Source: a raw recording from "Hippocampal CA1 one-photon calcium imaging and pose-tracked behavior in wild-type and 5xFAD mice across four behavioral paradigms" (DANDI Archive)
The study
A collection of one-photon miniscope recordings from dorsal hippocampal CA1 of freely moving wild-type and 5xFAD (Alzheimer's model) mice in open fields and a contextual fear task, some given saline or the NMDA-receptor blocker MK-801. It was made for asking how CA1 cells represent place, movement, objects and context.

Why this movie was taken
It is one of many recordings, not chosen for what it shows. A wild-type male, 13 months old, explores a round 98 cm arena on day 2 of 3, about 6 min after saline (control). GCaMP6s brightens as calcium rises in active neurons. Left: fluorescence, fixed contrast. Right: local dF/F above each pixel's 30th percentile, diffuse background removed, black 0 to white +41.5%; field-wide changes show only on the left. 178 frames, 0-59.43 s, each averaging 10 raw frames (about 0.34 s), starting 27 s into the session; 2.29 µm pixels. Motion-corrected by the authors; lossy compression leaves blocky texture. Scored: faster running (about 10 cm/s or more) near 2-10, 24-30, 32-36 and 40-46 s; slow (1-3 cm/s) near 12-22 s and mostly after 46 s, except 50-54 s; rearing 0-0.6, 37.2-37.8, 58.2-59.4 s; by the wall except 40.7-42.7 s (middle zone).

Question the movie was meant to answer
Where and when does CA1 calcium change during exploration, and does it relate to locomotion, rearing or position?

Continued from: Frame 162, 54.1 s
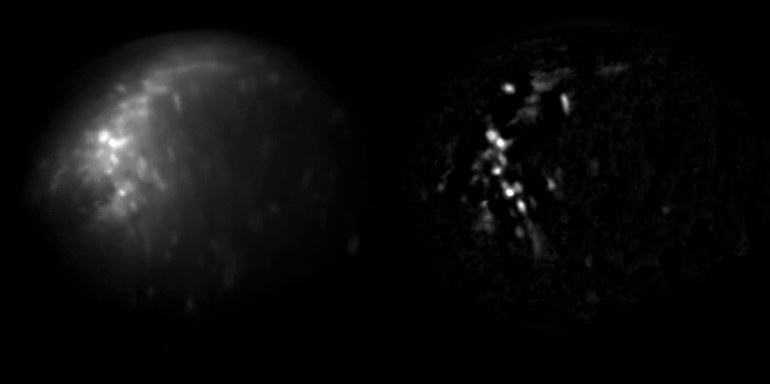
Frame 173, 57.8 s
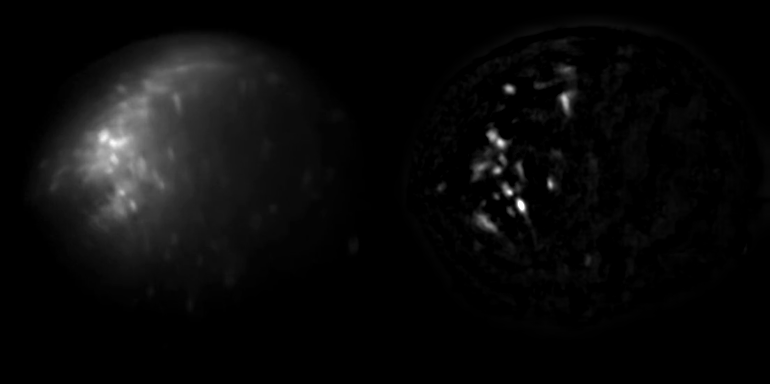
CA1 keeps a small set of cells firing as the mouse drops to slow walking, while others wind down. The compact neighbour that emerged at 53.4 s reaches the display ceiling by 54.7-55.4 s and stays near it, so it probably fired repeatedly. Its broad streak narrows into a thin process continuous with the cell by 56.4 s, then fades, which strengthens the dendrite reading, although a small change of focus could also have sharpened it. The older lower cell next to it declines slowly, as if its firing tapers.

Diffuse patches on the outer side rise by 54.7 s, and the lower one becomes elongated by 56.4 s before easing, probably overlapping cells or neuropil. The inner-side source dips, then brightens at 55.7-56.4 s, suggesting a fresh burst during slow movement. A slender source appears by 57.1 s. Field-wide fluorescence falls by about 9% over the same seconds, so these rises are local.

By 57.8 s signal flanks the isolated elongated cell, just before the scored rear. A source beside it also brightened around the previous rear, a suggestive but weak match.

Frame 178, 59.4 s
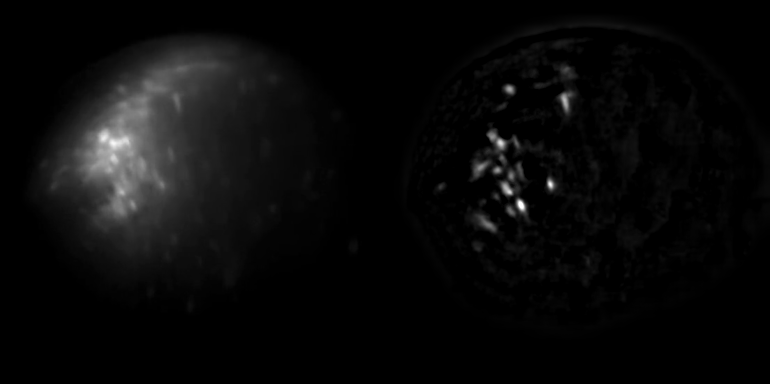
CA1 changes only a few cells as the mouse rears from about 58.2 s, so rearing triggers no general burst of activity; field-wide fluorescence instead falls by about 9% to its lowest level of the recording. The inner-side cell dips at 58.1 s, brightens by 58.4 s, peaks near 58.8-59.1 s and begins to ease by 59.4 s, which suggests a short spike train early in the rear. Because it also brightened during slow walking at 55.7-56.4 s, it is not specific to rearing; a place field at this stretch of wall or posture-related input could drive it. The upper cell that rose with the previous rear shows no matching burst now, only a slight late recovery, which weakens a rearing signal there.

A thin source beside the compact pair and a small one among the cells below it emerge by 58.8 s and persist. They may be dendrites or further cells; refocusing during the rear could contribute, since the whole field dims as they appear.

The signal flanking the isolated elongated cell does not grow, weakening its suggested link with rearing. The recently recruited lower cell stays bright while its process and the outer elongated patch fade, consistent with local calcium clearance.

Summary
CA1 pyramidal cells combine CA3 and entorhinal inputs under strong local inhibition, so few fire at once. Their bursts admit calcium, which GCaMP6s reports for a second or more afterwards. Here a small, changing set of cells stayed active through every behaviour. During the first run (2-10 s) cells joined in sequence, with a pair rising at 8.1-8.7 s. In the slow walk (12-22 s) several joined together near 14-15 s and others restarted around 17 s before the set thinned. New cells rose with acceleration (22.8-24 s), handed over during running, and others joined from 32.2 to 35.3 s. Recruitment continued through the middle-zone visit and return to the wall (41.0-45.7 s), braking (46-47.3 s) and slow walking. The last rear changed only a few cells.

Beneath this, field-wide raw fluorescence rose with running and fell with slowing. Two isolated sources should not be confused: the one inside the tissue at 0 s faded steadily, while the one present from about 12.8 s lay beyond the lit tissue and may be stray light.

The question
The movie answers this in two parts. Single cells change mainly in the brighter band of tissue, and their onsets do not follow speed (about 80 onsets, correlation with speed near 0.2): cells switch within runs (8.7, 29.5, 34.9 s) and start during slow walking (14-17, 48-49 s). The diffuse field does relate to locomotion, following speed with a lag of about 2 s (correlation about 0.75 in the dim half). Neuropil or out-of-focus activity could produce this, but static bright spots brighten with it, so light transmission, blood volume or focus may contribute. Three of five other recordings showed clear coupling, this mouse's day 1 only weakly.

Rearing evoked no general burst. The cell that rose at the 37.2 s rear fired again at 52 s without rearing and not at the last rear; the cell rising at 58.4 s had also risen at 55.7 s. Two linked sources rose in the middle zone (41.0-43.3 s), but running overlapped that single visit. Sequential onsets fit place fields without demonstrating them: that needs repeated passes and tracked position. Most signals halved over roughly 3-8 s, slower than GCaMP6s alone would impose (its calcium dissociation is 1-5 per second at 20 °C, PMC5138832), so firing probably tapers or calcium clears slowly.

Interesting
1. The isolated elongated cell switched on at 22.5-22.8 s, stepped up again at 28.9 s, and was still raised at 59.4 s. It could be a tonically firing neuron, possibly an interneuron, a cell with poor calcium clearance, or glia, since the CAG promoter is ubiquitous (PMC12536318). Many CA1 interneurons follow running speed in other work (PMC10808551), and this cell did not. I am confident of the persistence, not the cause. Whole-session traces and cell-type labelling would test this.

2. Many discrete spots outside the active band stay visible in raw fluorescence yet show little dF/F. They could be silent cells, unhealthy overexpressing cells, or constantly bright ones absorbed into the baseline. Confidence is moderate. Other sessions, and histology for nuclear GCaMP, would help.

3. Close neighbours tend to start together: sources starting within a second of each other lay nearer than shuffled onsets predict (127 versus 148 µm on average). Around the lower cells one saturates from 34.9 s to about 53 s, then the one below it takes over from 53.4 s. Shared input, one-photon blur, or the plateau-like local calcium waves that viral indicator expression can cause in CA1 (PMC11265795) could all explain it; no travelling wave was demonstrated here. Confidence is low. Source demixing, other expression levels or two-photon imaging could test it.

